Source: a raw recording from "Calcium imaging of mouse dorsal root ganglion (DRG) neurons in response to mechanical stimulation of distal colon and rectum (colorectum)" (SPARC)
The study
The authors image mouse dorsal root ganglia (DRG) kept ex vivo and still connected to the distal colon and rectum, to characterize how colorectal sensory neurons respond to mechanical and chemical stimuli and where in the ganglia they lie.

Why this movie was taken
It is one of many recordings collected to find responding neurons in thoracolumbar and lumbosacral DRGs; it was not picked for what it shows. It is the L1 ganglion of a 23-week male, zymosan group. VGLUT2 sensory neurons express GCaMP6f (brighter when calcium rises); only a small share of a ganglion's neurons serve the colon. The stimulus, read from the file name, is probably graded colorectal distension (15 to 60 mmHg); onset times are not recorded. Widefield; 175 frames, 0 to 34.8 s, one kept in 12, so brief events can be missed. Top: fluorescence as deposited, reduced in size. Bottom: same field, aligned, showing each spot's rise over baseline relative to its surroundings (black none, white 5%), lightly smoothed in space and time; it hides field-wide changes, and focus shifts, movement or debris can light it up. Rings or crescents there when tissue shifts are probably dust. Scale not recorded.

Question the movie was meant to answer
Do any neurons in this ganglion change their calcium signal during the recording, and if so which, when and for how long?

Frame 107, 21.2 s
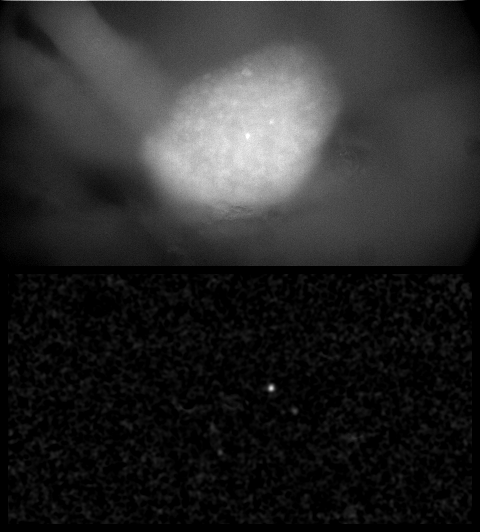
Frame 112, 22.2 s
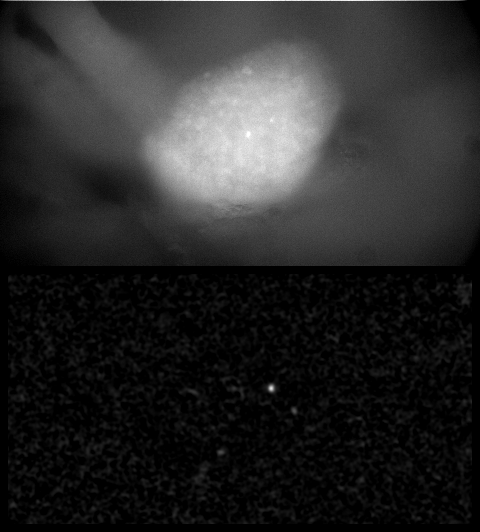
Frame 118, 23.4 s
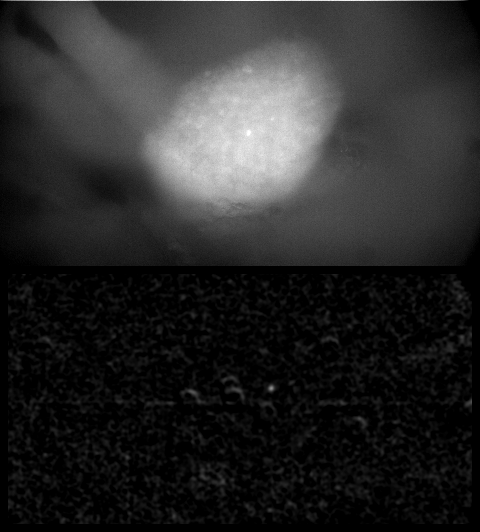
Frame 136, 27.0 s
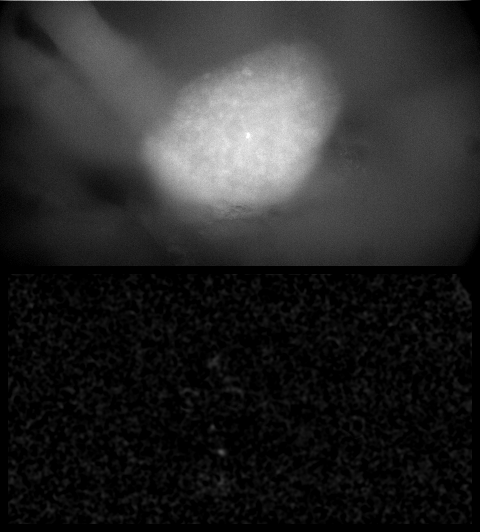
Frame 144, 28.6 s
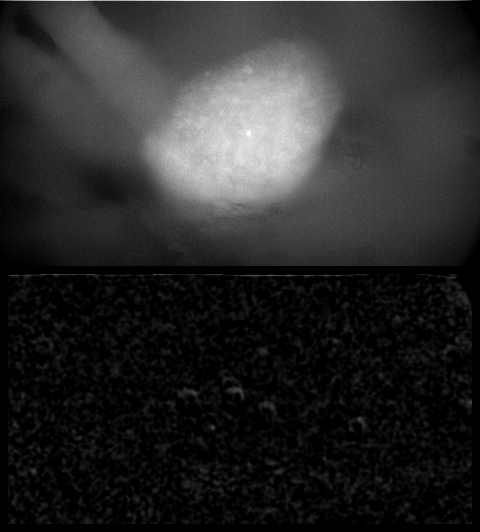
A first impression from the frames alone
The lower-ganglion neuron fires late in all three ganglion displacements and outlasts each release. Seen: the same compact site rises at about 19.4 s, 26.2 s and 31.4 s (weaker flickers at 29.0 and 30.4 s). These times are roughly 3.8, 4.2 and 2.8 s into the displacements that begin at 15.6, 22 and 28.6 s. Each signal continues past the release, and the third, during the largest displacement, is the strongest. The site shows no clear activity before the first displacement. The notes credit only the upper cell with firing during displacements, but this cell is at least as consistent. Inference: it may be a slowly recruited afferent driven by cumulative stretch, a secondary colonic contraction or a released mediator, rather than by the onset of wall tension. Three coincidences with no pressure record remain weak evidence.

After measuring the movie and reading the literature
Real active neuron; stretch link and lateness unproven
One sensory neuron in this ganglion really lights up, and in three of four recordings at this focus it was active during the largest gut stretch, but it also fired outside stretches and in one recording ignored the largest stretch, so neither a link to stretch nor a fixed late timing is proven.

The test that matters most came out against a confident stimulus claim. The neuron's activity follows displacement size with a mean correlation of 0.316 over four recordings, yet 18.5% of 389 control spots in the ganglion do as well, because the tissue moves with each step. No pressure log or no-distension recording was available.

What is solid is the neuron. The first reader saw a cell low in the ganglion that fired late in three displacements and outlasted each release. The spot is compact, stays within a pixel of one soma in raw aligned images and reaches 9% contrast. In each of four Lyr1 recordings its event exceeds all 24 neighbouring spots.

The described timing is not right. Activity begins near 18.3 s and continues through the first release and the whole second displacement to 27.8 s. In the third it is present from the onset, with the largest burst at 32.4 s. After releases two and three it falls within about a second, then rebounds slightly at 34.8 s. That decay is near the published single-spike transient of 1.3 s.

In the other distension recordings, moving borders and dust reveal four growing steps of about 5 s, matching the paper's 15 to 60 mmHg protocol. The main movie's three displacements are probably the upper three steps, an inference. The neuron was active in the top step in 3 of 4 Lyr1 recordings, in the smallest in 0 of 3, and under shear in 0 of 1. In 4d it fired throughout the top step, but also at 0-1.4 s before any step. In 6d it fired late in steps 3 and 4. In 7d it fired across the gap between steps 2 and 3 and not in the top step. Its top-step rise was matched by none of 389 controls in the discovery movie, 0.8% in 4d and 6.9% in 6d, and reversed in 7d.

I favour a high-threshold afferent at about 50%. The published class requires responses at 30, 45 and 60 mmHg; only 1 of 4 recordings shows that. Spontaneous bursting is a strong rival. Delayed recruitment is weak: four of six fresh onsets came 2.8 to 4.0 s into a step, two within 0.2 s, roughly what random timing gives.

Seen: a genuinely active soma and its times. Untested: its target organ, class and mechanism. This is one cell in one mouse. PMC7991386 is the nearest paper opened; only this cell's variable timing is left as new, and it is not shown to be a response. Low interest.

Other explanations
1. Spontaneous burster or non-colonic neuron, overlap by chance: about 37%. For: test (b) failed; activity outside steps; 7d opposite; other cells fire before or between steps. Against: no activity under shear, before the first step in 2d, or in the smallest step in 3 of 3; 4d top-step r = 0.84.
2. Slow recruitment by wall creep, secondary contraction or mediator: about 10%. For: of 6 fresh onsets near steps, 4 are late (2.8 s in 2d step 2; 2.8 s each in 6d steps 3 and 4; 4.0 s in 7d step 2) and displacement creeps. Against: 2 of 6 come within 0.2 s (2d step 3 displacement, 4d top step); under random timing in 5-s steps, 4 or more of 6 in the later half is ordinary (binomial about 0.34, calculated by hand). Activity ends at or within about 0.2 s of release in 4d and 6d top steps.
3. Motion, focus or dust artefact for the events themselves: about 3%. Against: test (a), a check. But motion does contaminate step correlations: control spots have SD 0.34 in mean r, and the site 'left' has r about -0.3 to -0.55 in all four movies, probably motion or dust (not tested).
Percentages are judgement.

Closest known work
Nearest: PMC7991386 (opened). Same lab, preparation, steps and thoracolumbar ganglia; defines HT-muscular afferents as responding at 30, 45 and 60 mmHg. This cell fits that in 1 of 4 movies. What is left as new: only the trial-to-trial timing of one cell, unproven as a stimulus response.
PMC6513768 (opened in part): 791 lumbosacral neurons, same stimuli, 18.2% HT-muscular in L6; GCaMP6f back to baseline in 1-2 s; sparse spikes near threshold, which could give variable onsets. Differs: L5-S1, no zymosan.
PMC6288476 (passages): serosal/vascular high-threshold afferents respond above 40 mmHg; no delay result seen.
PMC3791392 (passages): afferent endings fire to maintained stretch with muscle paralysed; endings, not somata.
PMC13254814 (bladder preprint, passages): type III afferents respond to noxious pressure; other organ.
PMC12401814 (keyword search only, no match).
Not opened: PMC4983623, PMC5754853.

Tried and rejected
Step-size correlation as proof: rejected, 18.5% of 389 control spots match it. My earlier statement that other active sites show no correlation was too generous: 'left' is consistently negative. Panel correlations agree in order: 0.58, 0.57, 0.24, -0.01 for 2d, 4d, 6d, 7d.
Fixed late onset and general persistence: rejected. Residual dy in the other movies as stimulus marker: rejected, since those deposits look already aligned; borders and dust used. Subpixel search for a 15 mmHg step in the main movie: at most 0.07 px, no release, inconclusive. Main step 1 was assumed in a check, dropped in checks.
PROCESSING: no projection was used for timing. One frame in 12 is kept (0.2 s) and traces were smoothed over about 0.2 s, so onsets are uncertain by roughly 0.2-0.4 s and brief spikes can be missed; this cannot create the multi-second events, which are also in the aligned raw panel. The >0.9% threshold affects epoch edges. The 20th-percentile baseline and ring contrast let dust produce false step-locked dips or rises of about 1% (7d and Lyr2_2d step 4). The excerpt of still frames shown to the first reader probably produced the three-burst impression (inference).
No search found a late-onset colorectal distension afferent.

